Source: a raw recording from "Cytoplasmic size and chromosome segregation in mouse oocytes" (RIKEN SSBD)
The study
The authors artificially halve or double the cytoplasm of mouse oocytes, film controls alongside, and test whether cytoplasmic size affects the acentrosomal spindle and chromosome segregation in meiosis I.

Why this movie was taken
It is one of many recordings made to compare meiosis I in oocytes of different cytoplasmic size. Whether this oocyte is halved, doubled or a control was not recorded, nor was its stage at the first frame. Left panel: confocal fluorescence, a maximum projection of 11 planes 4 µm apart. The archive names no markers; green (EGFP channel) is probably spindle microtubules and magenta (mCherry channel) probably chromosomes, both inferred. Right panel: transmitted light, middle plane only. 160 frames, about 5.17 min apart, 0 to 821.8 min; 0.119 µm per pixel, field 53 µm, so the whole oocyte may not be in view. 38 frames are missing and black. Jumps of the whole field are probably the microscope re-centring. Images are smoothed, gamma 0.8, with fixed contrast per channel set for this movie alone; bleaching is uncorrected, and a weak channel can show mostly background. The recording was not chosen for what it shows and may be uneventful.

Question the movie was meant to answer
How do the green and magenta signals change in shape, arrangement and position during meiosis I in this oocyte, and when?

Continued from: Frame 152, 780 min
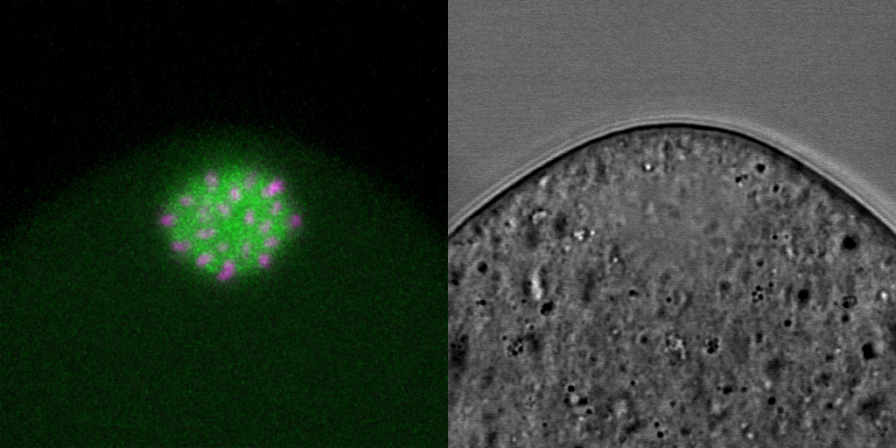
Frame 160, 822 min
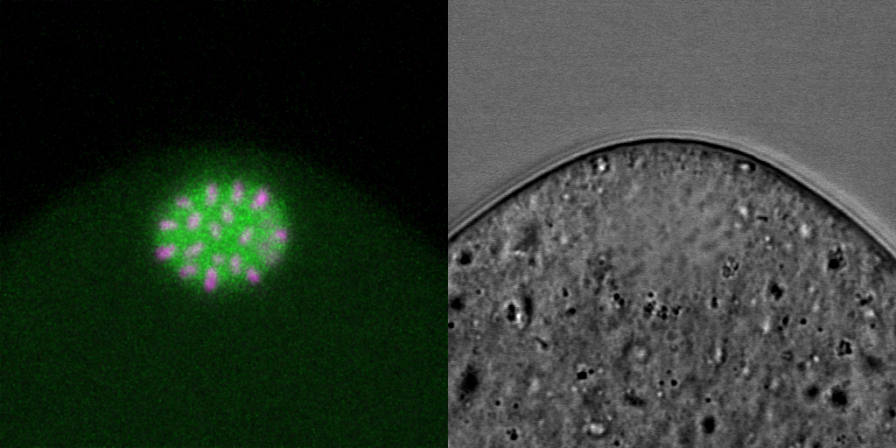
The oocyte ends the recording holding its meiosis II spindle and dyads in a stable arrangement, most likely metaphase II. Roughly 20 bodies stay separate and keep similar spacing, and those at the rim often point outward. Elsewhere, mouse chromosome arms splay from the spindle while the centromeres hold its microtubules, which could explain this pattern.

Transmitted light now helps resolve my earlier ambiguity: at 786, 801 and 806 min, many dark bodies, probably the dyads, appear together within the granule-free spindle zone in the middle plane. This favours a plate seen face-on over a collapsed ball, and argues against two sets separating in depth, although depth of field limits the test.

The spindle broadens to about 18 µm near 801 min, then returns to about 15–16 µm, more like brief tilting than remodelling. It stays 4–5 µm beneath the cortex. No second anaphase is evident, consistent with arrest awaiting fertilisation, in which Emi2 is known to restrain APC/C.

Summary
The oocyte completed meiosis I without centrioles: its chromosomes and organizing centres probably nucleated a microtubule mass that became bipolar. The germinal vesicle broke down between 36 and 41 min, when the nucleolus vanished and the chromatin collapsed. The probable microtubules accumulated from about 60 min, formed a mass about 20 µm across by 83 min, and stretched to about 28 µm by 103 min and 31–32 µm by 140 min. The bivalents gathered near the equator by 217–222 min, spread again, and formed a plate about 7 µm deep at 357–367 min, while the spindle, parallel to the cortex, crept toward it. Homologues probably separated between 450 and 465 min. By 486 min the two sets lay about 30 µm apart, one in the emerging polar body, and the furrow squeezed the central spindle until its signal was interrupted at 563 min. The oocyte rebuilt a bipolar spindle by 574 min, and its dyads congressed. It ended with roughly 20 separate bodies on a stable spindle, most likely in metaphase II. CDK1, checkpoint and APC/C control are inferred from other work.

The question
The movie answers this clearly for the main sequence, partly for detail. The EGFP signal goes from diffuse (0 min) to a mass (83 min), a bipolar spindle (103–465 min), two bundles joined at a waist (486–501 min), then a second spindle (574 min). Its gap to the cortex shrinks from about 10 µm (124 min) to 4–5 µm (465 min). The mCherry signal goes from a perinucleolar ring to a collapsed mass (41 min), scattered bivalents, a plate or belt (351–450 min), two loose groups (465 min), two compact sets (486 min) and separate dyads. Tilt, cropping and missing frames limit measurements of alignment and migration. Marker identities are inferred, and the unknown size class prevents any conclusion about cytoplasmic size.

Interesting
1. Alignment was slow and perhaps reversible: the bivalents narrowed to about 9 µm along the axis by 222 min, reopened to about 17 µm by 269 min, and made their tightest plate only near 360 min. The broad belt before anaphase is probably mostly a tilted plate, since the single transmitted-light plane usually shows a band about 5 µm deep. I am fairly sure of the first gathering, less of the reopening. Three-dimensional kinetochore tracking with Mad2 and a securin reporter, across size classes, would test whether attachments are lost and remade.

2. The spindle approached the cortex sideways, lay nearly parallel to it at 465 min and had swung across it by 486 min. Elsewhere, falling CDK1 activity at anaphase triggers actin-driven spindle movement into a protrusion (PMC6168559), which may orient it late. I am fairly sure of the swing, but whole-cell rolling could contribute. Imaging cortical actin and myosin, with acute inhibition at anaphase, would help.

3. The two chromosome sets diverged: the oocyte's rebuilt a bipolar spindle within about 90 min, while the polar body's stayed compact until 574 min, then loosened into faint clumps. Unequal cytoplasmic supply or CDK1 activity could explain this. I am confident of the divergence, not of the cause, since the polar body left view at about 656 min. CDK1 sensors, or experimentally enlarged polar bodies, could separate these.

